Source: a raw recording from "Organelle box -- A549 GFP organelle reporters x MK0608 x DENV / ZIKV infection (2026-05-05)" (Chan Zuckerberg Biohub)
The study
Live human lung adenocarcinoma A549 cells carry one GFP organelle marker and one mCherry virus reporter. Wells combine DENV, ZIKV or no infection with MK-0608, an inhibitor of viral genome replication, or its solvent DMSO.

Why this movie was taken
It is one of 16 fields of well C2, uninfected with DMSO, the vehicle control; the matching uninfected well C3 has 30 µM MK-0608. Fields of a well may overlap and are not independent replicates. Top left: GFP-TOMM20 (mitochondrial outer membrane). Top right: label-free phase, one plane. Bottom left: mCherry pAL40, a DENV infection sensor; from general knowledge, such sensors are anchored in the endoplasmic reticulum and enter the nucleus once cut by viral protease. Bottom right: merge, GFP green, mCherry magenta. Spinning-disk confocal, 0.353 µm per pixel. Four frames at 0, 6, 12 and 18 h after the first; cells can move, divide or detach unseen between them. GFP is a maximum projection that may miss part of the cells' depth. Fluorescence is reduced in size, at gamma 0.7 and fixed contrast; bright parts can saturate. Bleaching, drift and focus are uncorrected.

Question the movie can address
Without virus or drug, what do the mitochondria, the sensor and the cell layer look like over 18 h, and does anything change?

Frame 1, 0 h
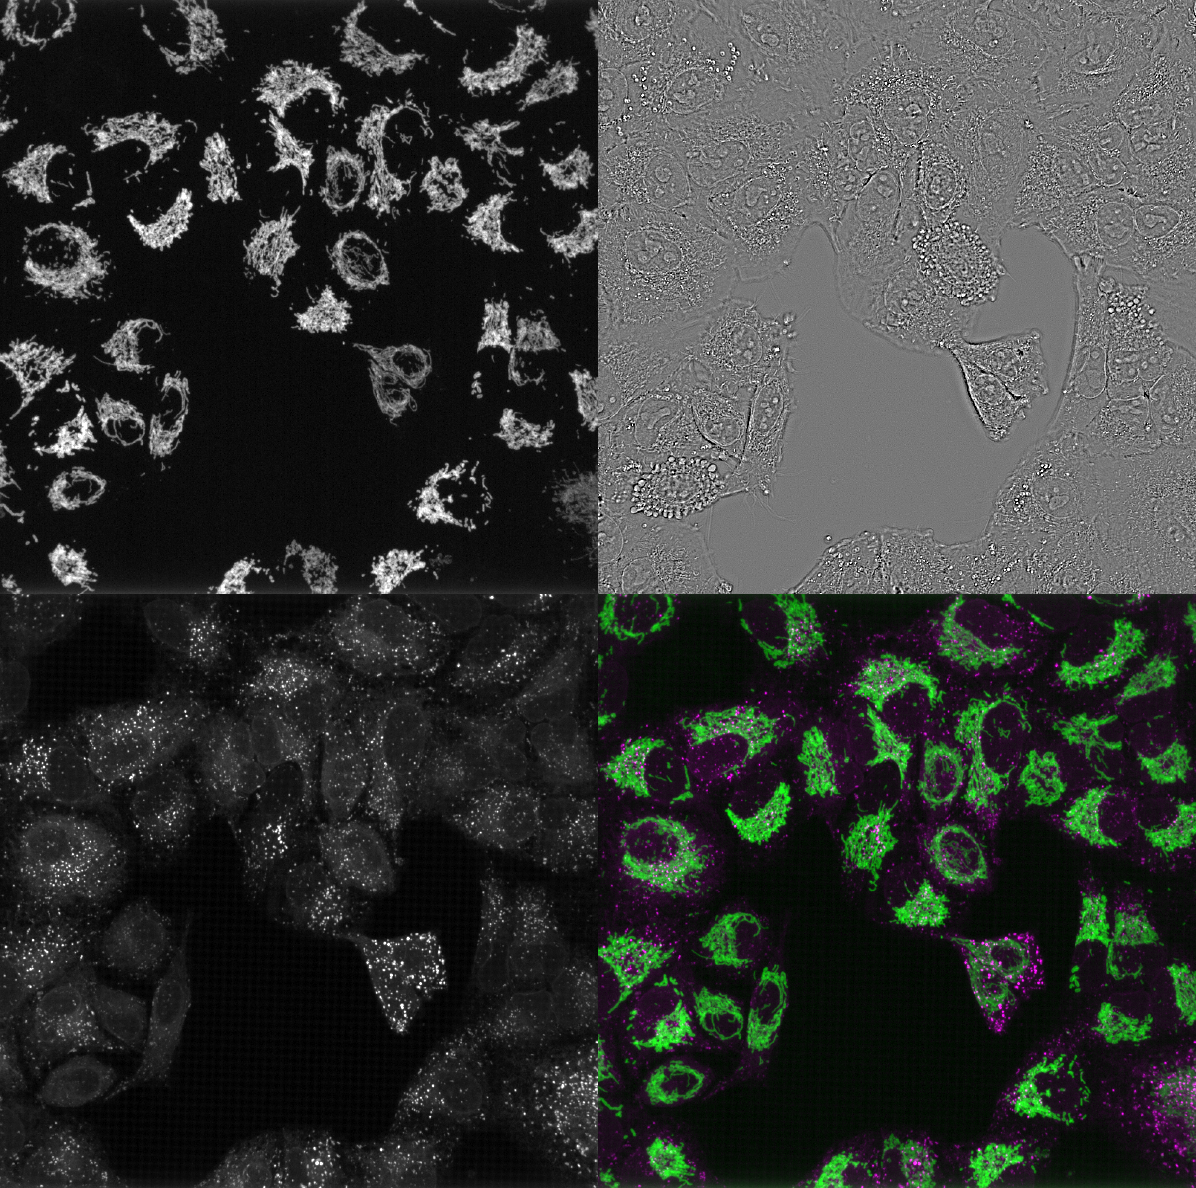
These A549 cells, a lung adenocarcinoma line with alveolar type II-like features, form a spreading epithelial sheet around a cell-free gap. Mitochondria supply ATP and continually fuse, divide and travel along microtubules; TOMM20 in their outer membrane reports their layout. The pAL40 sensor should remain outside the nucleus unless DENV protease cuts it. With neither virus nor drug, this field sets the baseline for mitochondrial shape, sensor location and sheet growth.

Most cells hold well-connected, tubular mitochondria gathered near the nucleus, often as a crescent on one side. A cell below the gap has shorter, separate pieces, so networks already vary without infection. A few cells are packed with refractile vesicles or droplets, and in at least two of them the mitochondria form a ring close around the nucleus, perhaps because the inclusions crowd the outer cytoplasm. Near the upper left, a cell with a clear nucleus lacks both markers, so a dark patch in fluorescence is not always a gap.

The sensor is faint and diffuse with bright cytoplasmic puncta. Most nuclei are dimmer than the mitochondria-rich cytoplasm around them and several have a faint rim, as expected for an uncut, ER-anchored protein, since the nuclear envelope is continuous with the ER. In a few small, compact cells the nuclear region is about as bright as the cytoplasm or slightly brighter, probably from ER above and below it. The puncta may be mCherry accumulating in lysosomes, or aggregates; they vary widely between cells. Two small, adjoining cells protruding into the gap have many puncta and thin, dimmer mitochondria; they could be recent daughters, but no division has been seen.

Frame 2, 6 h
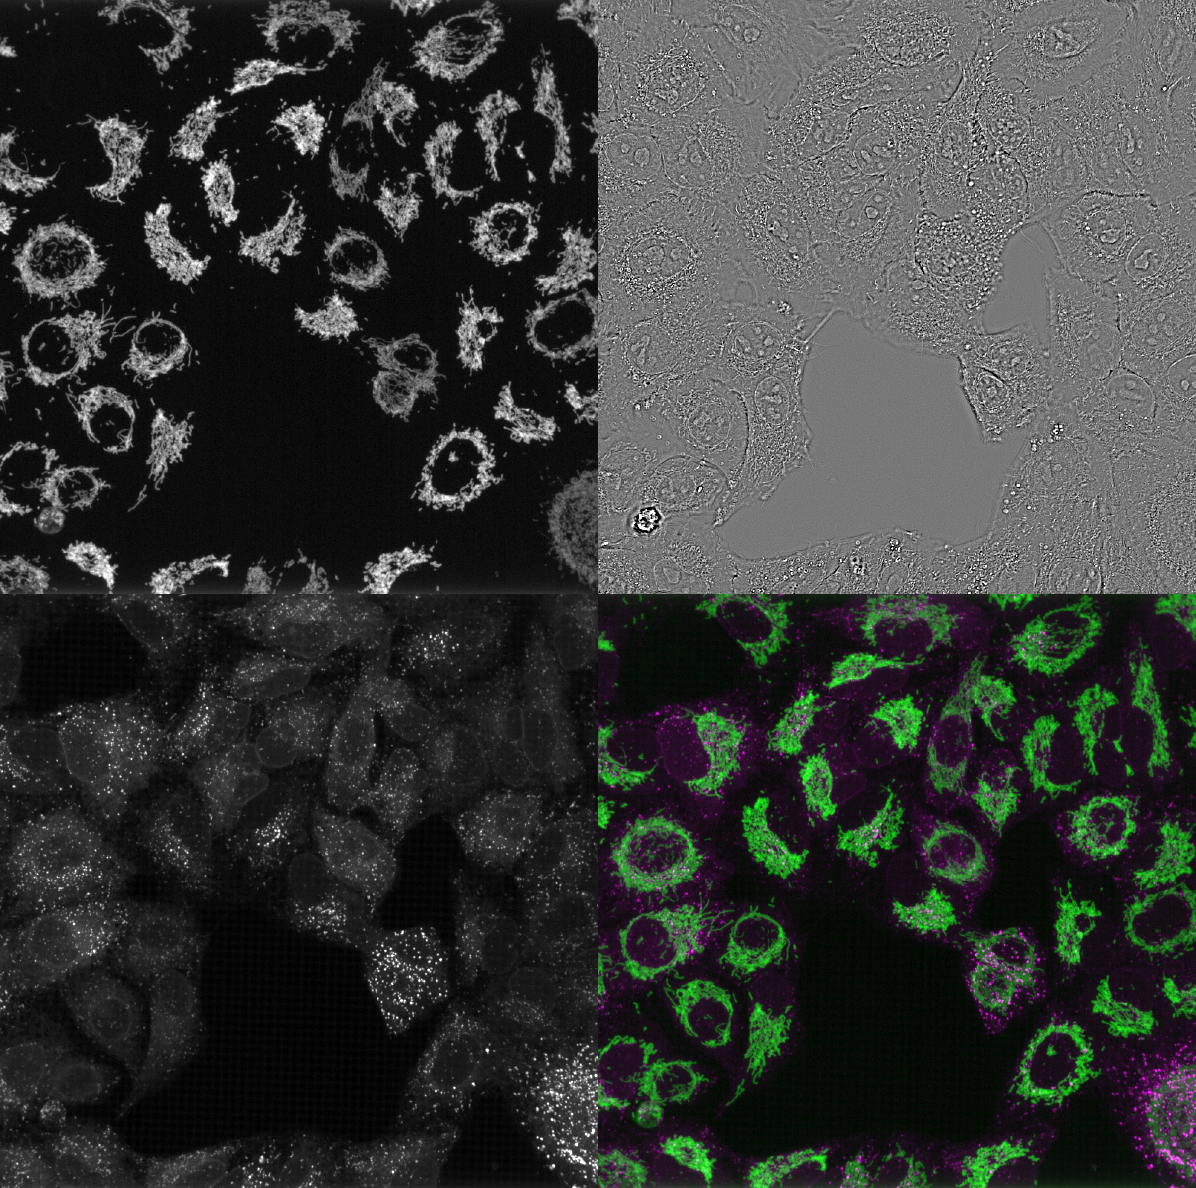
The sheet is still advancing into the open space. Cells on the left and lower borders have moved inward, and the small pair now meets the right-hand border, cutting off a pocket from the main gap. Edge cells probably crawl on actin-driven lamellipodia; unseen divisions could also add cells.

Mitochondria remain tubular but are rearranged: several left-border crescents now enclose their nuclei, and the cell below the gap, still with short pieces, has a fuller ring. Spreading and microtubule-based transport could do this. Since rings occur in cells without obvious inclusions, and the lower-left cell keeps its ring although its droplets no longer stand out, crowding now looks a weaker explanation. Droplets could have been consumed or released, or be out of focus.

Beside that ring sits a small, round, refractile body containing TOMM20, probably a dying cell or shed fragment. The sensor shows no clear nuclear accumulation, and its puncta persist, densest in the pair and a large lower-right cell.

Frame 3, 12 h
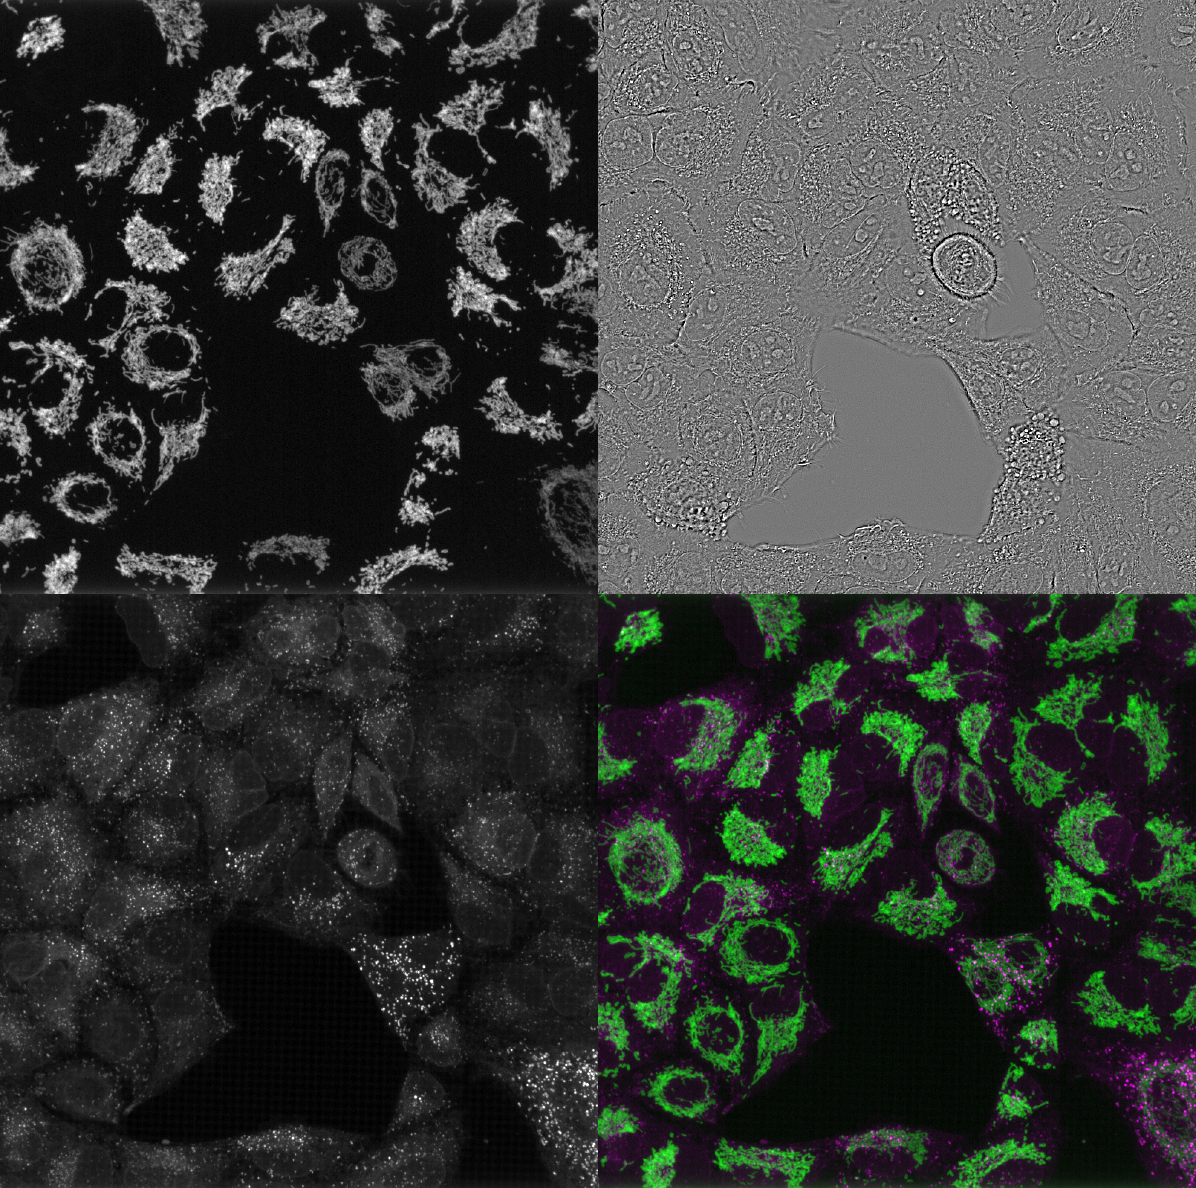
The sheet is proliferating as well as spreading. The droplet-rich cell beside the pocket has rounded up, leaving thin retraction fibres. This fits mitosis, when adhesions loosen and the cortex tightens. Its slender mitochondria and its sensor both surround a central zone where TOMM20 is nearly absent and the sensor about half as bright, most simply the chromosomes and spindle; in other human cells the spindle lies in a zone kept largely free of ER and organelles (PMC9066052). The surviving network also argues against death, though chromosomes are unlabelled. The cell below the gap with short mitochondria has given way to two small cells with facing clumps of similar pieces, probably daughters that inherited its organelles. Above the rounded cell, two slender cells with equally dim networks probably replace one dim cell. Both probable pairs are now crowded with refractile inclusions. Neither division was caught.

The main gap shrinks by about a fifth, to roughly 3,500 µm², as left and lower cells advance and the punctate pair flattens along its border. The lower-left cell again looks droplet-filled, making lasting droplet loss unlikely; the round body beside it has gone, detached or cleared.

Sensor puncta persist, the brightest somewhat dimmer, without clear nuclear accumulation. In the rounded cell the central dip in sensor, rather than a peak, gives no sign of cleavage.

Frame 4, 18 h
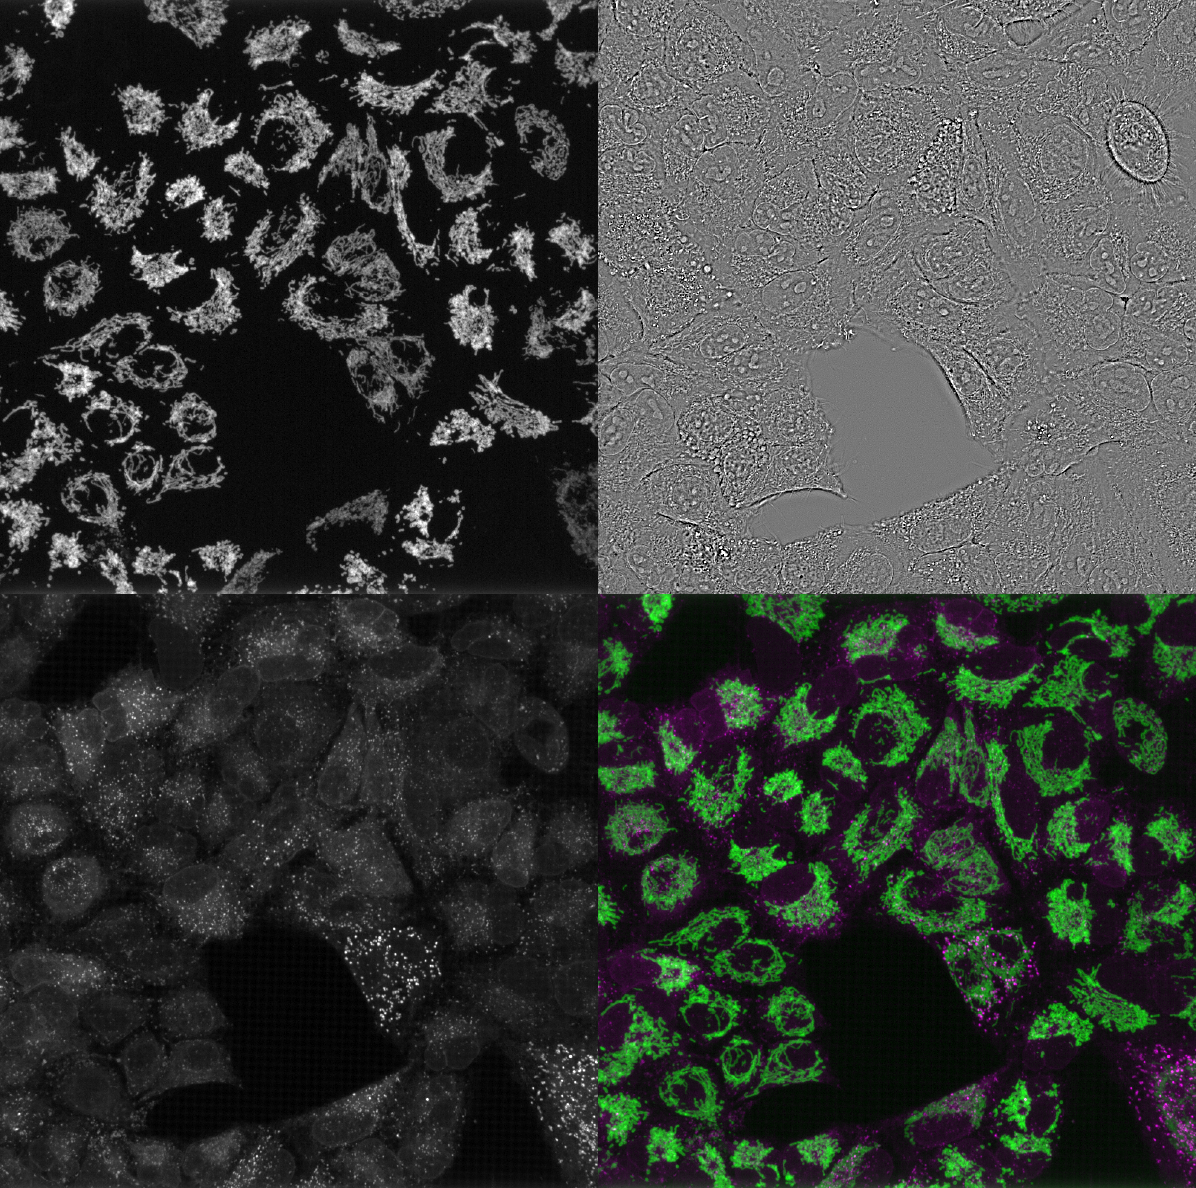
The sheet keeps proliferating and closing its space. Where the droplet-rich cell had rounded, two flattened, adjoining cells now share its dim, slender mitochondria, strongly supporting mitosis. The large ringed cell at the left edge has probably divided too, leaving two smaller ringed cells; two cells left of the gap seem to have become four, and the ringed cell just above those probably became two. At upper right another cell has rounded, with retraction fibres. Its mitochondria and sensor surround a darker, sensor-poor centre, as in the cell that rounded earlier, so it is probably in mid-mitosis.

The pocket has closed and the main gap has shrunk by more than a quarter, to about 2,500 µm², nearly pinched in two as left and lower cells converge, so spreading and added cells both probably contribute. Mitochondria remain mostly tubular, with no field-wide fragmentation or loss of TOMM20 signal; daughters resemble their likely parents. The lower-left cell's droplets have faded again, and below it lies a coarse refractile patch with faint, broken TOMM20, perhaps a dying cell or debris.

Sensor puncta persist, densest in the same pair and the large lower-right cell, with no clear nuclear accumulation. The brightest are dimmer than at 0 h while diffuse sensor is not, which bleaching, turnover or dilution by division could explain. Over 18 h, this vehicle-control baseline is therefore a growing, rearranging layer; puncta, rings and droplets all occur without virus.

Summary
A549 cells form an epithelial sheet that fills space by crawling and dividing, while their mitochondria fuse, divide and move along microtubules. At 0 h most cells held tubular TOMM20 networks beside or around the nucleus, and the sensor was faint with cytoplasmic puncta and faint nuclear rims. By 6 h the sheet had advanced, the punctate pair met the right-hand border and several mitochondrial crescents had become rings. At 12 h a droplet-rich cell had rounded on retraction fibres, its slender mitochondria and sensor surrounding a dim centre, and two cells stood where one with short mitochondria had been. By 18 h two flattened neighbours occupied the rounded cell's place, strongly supporting mitosis, several more cells near the left edge and gap had probably divided, and another cell had rounded with a similar sensor-poor centre. The pocket had closed and open space had fallen from about 6,500 to 2,500 µm². Migration and added cells probably both contributed. One refractile, TOMM20-containing body at 6 h and a refractile patch with broken TOMM20 at 18 h suggest occasional death or shedding. No field-wide mitochondrial breakdown or clear nuclear entry of the sensor appeared.

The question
The movie answers this clearly for this field in qualitative terms, and only partly for the vehicle control as a whole. The layer does change: all four frames show it filling in, and 12 and 18 h give the best evidence of division. Mitochondria change arrangement but stay mostly tubular, with short-piece cells as a minority from 0 h. The sensor stays punctate and most nuclei are dimmer than the cytoplasm around them, although a few compact cells have nuclear regions as bright or slightly brighter without any virus, so slight leakage could be hidden and brightness over a nucleus alone would not prove cleavage. Its brightest puncta dim, covering about two fifths less area by 18 h, while diffuse sensor does not fall. Two other fields of this well and one MK-0608 field show similar dimming, so it is not peculiar to this field; bleaching, turnover and dilution by division are not separated. Six-hour gaps make lineages inferences, and signal levels are uncorrected. One field cannot show well-to-well variation, and without untreated or infected cells it cannot isolate effects of DMSO, MK-0608 or virus.

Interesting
1. The cells densest in sensor puncta, the pair and the large lower-right cell, also have relatively dim TOMM20 throughout. They may differ in transgene expression or in lysosomal turnover; mCherry can keep fluorescing in lysosomes (PMC3931630). The association rests on three cells: across the rest of the field local puncta density and TOMM20 brightness are unrelated, and only one of three other fields shows a weak inverse link. LAMP1 staining, endogenous TOMM20 staining and per-cell quantification would test it.

2. Refractile inclusions come and go. They are obvious at lower left at 0 and 12 h but not at 6 or 18 h, and they crowd two probable daughter pairs at 12 h and some of the probable daughters left of the gap at 18 h, though not the two cells that replaced the rounded one. They could be lipid droplets, lamellar bodies or vacuoles whose visibility changes with cell height, which would be greatest in compact cells soon after division. Lipid droplets occur in A549 cells, but lamellar bodies were reported after about three weeks of culture in a differentiating medium (PMC5085087), so droplets seem likelier. Real turnover is uncertain. A neutral-lipid dye, ABCA3 or LAMP1 labelling and phase z-stacks would separate these.

3. Short, separate mitochondria persist in the probable lineage of the cell below the gap through 18 h, suggesting an inherited fission-prone state. Confidence is low to moderate. Imaging every few minutes, photoactivation fusion assays and DRP1 inhibition would test it.

